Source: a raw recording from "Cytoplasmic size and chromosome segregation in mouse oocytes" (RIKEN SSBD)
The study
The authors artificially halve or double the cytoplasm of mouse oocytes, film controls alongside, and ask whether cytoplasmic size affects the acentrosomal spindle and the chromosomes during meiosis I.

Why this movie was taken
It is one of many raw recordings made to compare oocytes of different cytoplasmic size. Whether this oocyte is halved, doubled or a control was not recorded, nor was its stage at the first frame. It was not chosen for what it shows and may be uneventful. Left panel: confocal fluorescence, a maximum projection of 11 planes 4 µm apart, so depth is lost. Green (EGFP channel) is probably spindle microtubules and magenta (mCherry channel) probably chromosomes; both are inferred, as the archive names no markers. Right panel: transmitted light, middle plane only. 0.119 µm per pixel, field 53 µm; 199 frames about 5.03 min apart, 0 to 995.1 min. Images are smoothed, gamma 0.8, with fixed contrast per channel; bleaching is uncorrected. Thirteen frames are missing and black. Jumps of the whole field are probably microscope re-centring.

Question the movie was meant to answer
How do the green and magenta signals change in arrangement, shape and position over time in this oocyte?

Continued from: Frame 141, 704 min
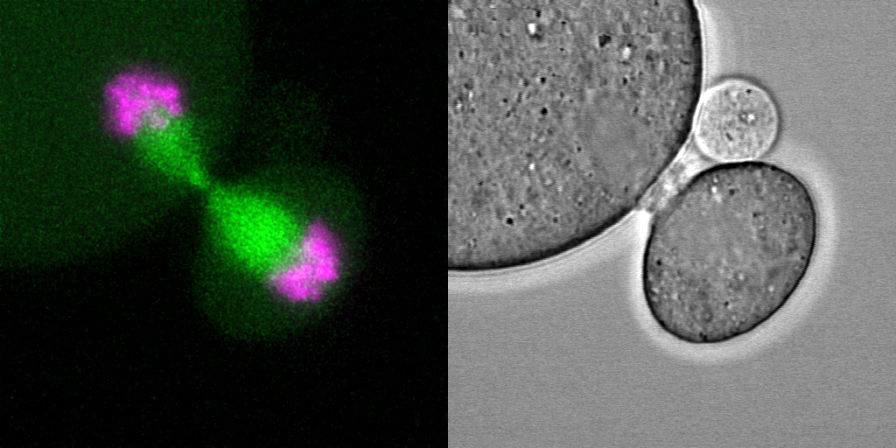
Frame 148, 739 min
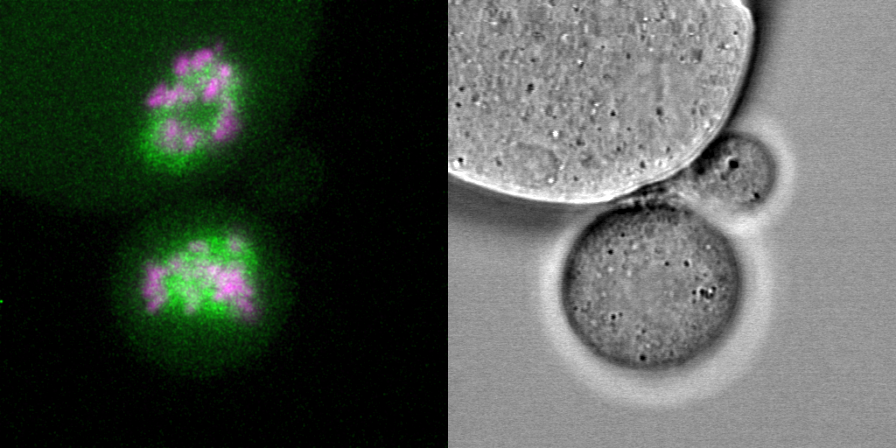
The third oocyte has dismantled its midzone link and moved straight into meiosis II spindle assembly. The link was a faint thread at 709 min and undetectable by 714 min, as the oocyte's microtubules drew back toward its chromosomes. By 719 min they form an elongated mass about 18 by 9 µm, and by 729 min separate chromosomes, probably sister pairs, lie around it with microtubules extending beyond them on opposite sides. Elongation thus follows the last visible link within about 10–20 min, much as in the second oocyte. This fits other mouse oocytes, where meiosis II spindles become bipolar in under an hour without needing kinetochores (PMC7253481). By 739 min the chromosomes form an open ring around a dimmer centre, probably a prometaphase belt viewed obliquely, without an aligned plate.

The polar body also reorganises: its chromosomes disperse around a compact microtubule ball, then mostly flank it by 739 min. No poles are clear, but this is more order than the second oocyte's polar body showed, suggesting its cytoplasm still supports chromatin-driven assembly. It has rounded to about 22 µm. Separation of the sets falls to about 20 µm, probably through rolling and set movement. Abscission remains unproven.

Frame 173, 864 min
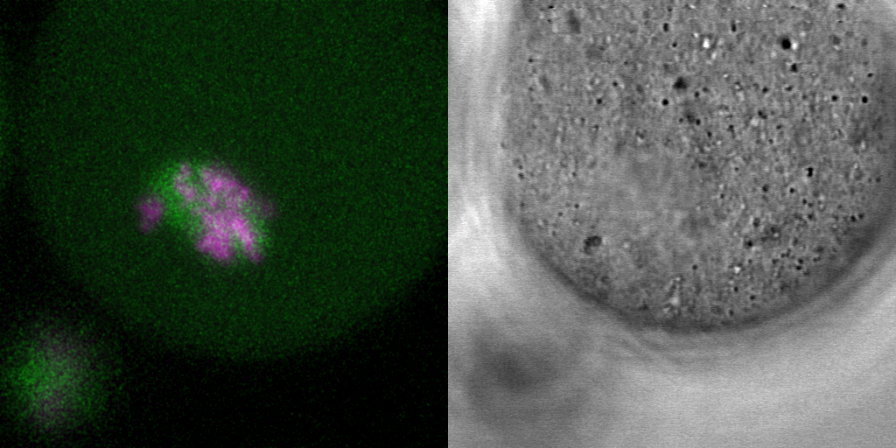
The third oocyte has built a bipolar meiosis II spindle but has not gathered all its chromosomes into a plate. At 759 min, separate bodies lie scattered over a round, roughly 12 µm microtubule mass. By 804–824 min most occupy an uneven band across a spindle 16–17 µm long, but two lie near one pole, and at 864 min at least one still sits beyond the microtubules there. Congression is therefore slow or faulty despite the rapid start, probably because some sister pairs lack stable attachments to both poles. Rotation blurs the exact alignment, and no sister separation is evident; metaphase II arrest is not established.

The polar body's microtubules lengthen from about 15 to 18–21 µm at 749–779 min, apart from one compact, probably end-on view at 764 min. At 759 min they extend on opposite sides of a loose chromosome band, suggesting bipolar sorting, but the order does not last: chromosomes form two rows beside the array at 749 min, two clumps along it at 769 min, and lie scattered along it at 779 min. Bipolarity there is thus doubtful, with no stable plate. Its later fading is probably defocus. The two chromosome sets separate from about 20 to 33 µm by 779 min, supporting rolling or movement along the cortex.

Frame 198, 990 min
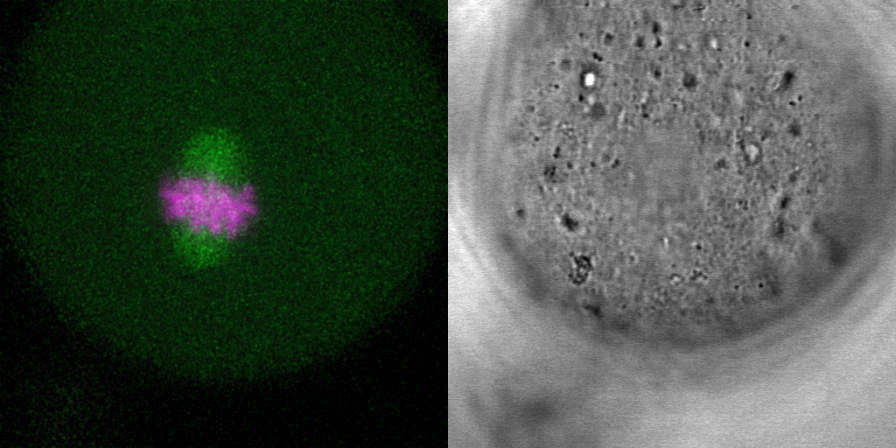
The third oocyte has completed its delayed congression and now holds a bipolar meiosis II spindle with its chromosomes aligned. Chromosomes still flank the microtubules toward one pole at 885 min, but by 905 min they have joined a ragged band, which stays together and looks tidier from 950 min. At 990 min the band is about 12 µm wide across a roughly 17 µm, nearly side-on spindle, with microtubule caps on both sides. The earlier misalignment therefore looks slow rather than permanently faulty: the stray sister pairs probably gained attachments to both poles, though tilt affects the apparent tidiness.

No sister separation follows for about 85 min, which fits metaphase II arrest better than before. The spindle axis swings about 70° between 885 and 910 min and gradually returns, then rocks by nearly 30° one way and back between 980 and 990 min. During the fastest steps the granules turn by only a few degrees, so the spindle is mostly pivoting within the cytoplasm rather than being carried by a rolling cell. It looks well inside the cell's projected outline, but could still lie under the upper or lower cortex. The polar body's chromatin reappears faintly, on and off, between 890 and 955 min, confirming that its fading is mainly defocus.

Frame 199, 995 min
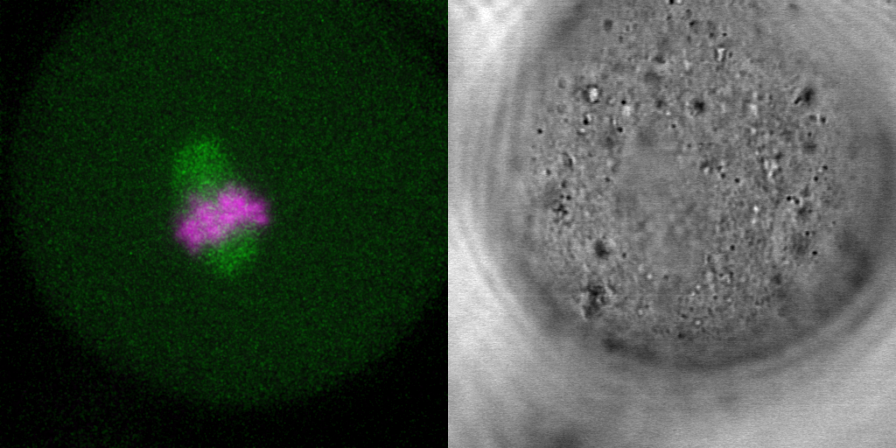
The third oocyte is holding its aligned meiosis II spindle while pivoting it within the cytoplasm. In five minutes the chromosome band and the microtubule caps swing the same way by about 30°, reversing the previous step, so the spindle is rocking rather than turning steadily. The coarse granule clusters nearly keep their mutual arrangement and show no measurable rotation. This again favours pivoting over whole-cell rolling, although granules also drift independently. Weak anchoring, cytoplasmic flow or actin forces may let the spindle turn; none is labelled.

The spindle stays about 17 µm long and its band about 12 µm wide, with no sister separation, so metaphase II arrest remains the best reading at the end of the recording. The microtubule half extending away from the cell's visible edge looks longer, probably through tilt. An elongated granule-poor zone matches the spindle, again consistent with organelle exclusion. Whether the spindle lies deep or against an upper or lower cortex remains unresolved.

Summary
Mouse oocytes build spindles without centrioles: microtubules grow around chromatin and sort into two poles. The field follows apparently three oocytes, whose continuity across shifts is unproven. In the first, the germinal vesicle lost its barrier to the reporter by 15 min, and polymer appeared beside the chromosomes at 35–40 min. By 126 min bivalents surrounded an apolar microtubule ball, and at 206 min they briefly appeared as a band. The second oocyte held a bipolar spindle with imperfect alignment, parallel to the cortex when seen side-on. Homologues parted at 467–472 min as the axis turned about 65° into a growing polar body. Midzone microtubules narrowed, then vanished by about 553 min; a chromatin-associated mass elongated by 563 min and became a bipolar meiosis II spindle with a chromosome band by 583–593 min. The third oocyte, in late cytokinesis at 689 min, lost its visible link by 714 min and had an elongated, probably bipolar spindle by 719–729 min. Its stray chromosomes joined the band only by 905 min. No sister separation followed through 995 min, consistent with metaphase II arrest, probably through APC/C restraint.

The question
Partly answered. Microtubules change from diffuse signal to a chromosome-associated ball, a bipolar barrel, a narrowing midzone, and then a new, shorter spindle. Chromosomes go from nuclear patches to bivalents around the ball, a loose band, two compact sets about 25–29 µm apart, rings, and finally an aligned band. Frames at 0, 126, 382, 432–487, 558, 583–613 and 990–995 min show this best. The sequence is assembled from several cells, and projection, tilt and re-centring prevent continuous position tracking. Before anaphase the second spindle crept only about 2–3 µm toward the cortex, but already lay close to it. Marker identities are inferred. The first and third oocytes measure roughly 54–57 µm, and the second, fitted less well, is similar. Most fits in other recordings of the set give about 64–74 µm. That suggests halved cells, but unrecorded treatment and no control in the field mean this movie alone cannot test effects of cytoplasmic size.

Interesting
1. The second oocyte's spindle turned from parallel to nearly perpendicular to the cortex within one interval at anaphase onset (467–472 min), as the bud formed. Cortical actomyosin or actin-driven spindle movement at anaphase could do this; a parallel start in meiosis I is debated (PMC6168559). High confidence in the change of axis, moderate in true rotation. Test: three-dimensional imaging every 30 s with actin labelled, in oocytes of different volume.

2. In the second oocyte, oocyte-side midzone signal halved between 482 and 543 min while the polar-body half stayed within about 10%. In the third the oocyte half also held only about half as much, but did not fall between 689 and 714 min. The two cytoplasms may regulate microtubule stability differently, or crowding in the polar body may retain polymer. Moderate confidence; tilt and saturation contribute. Test: photoactivate tubulin in each half and measure turnover, with midzone proteins labelled.

3. At 980–995 min the third oocyte's meiosis II spindle rocked back and forth by nearly 30° per five minutes while granules turned by no more than about 4°. Weak cortical anchoring or cytoplasmic flow could allow pivoting. Moderate confidence, from three intervals. Test: track spindle, granules and cortex in three dimensions at shorter intervals, with and without acute actin inhibition.

4. The third oocyte's polar body organised microtubules around its chromosomes, with a loose band at 759 min but two clumps at 769 min. Its cytoplasm may still support spindle assembly. Moderate confidence in organisation, low in bipolarity. Test: pole and kinetochore markers in polar bodies of different volume.

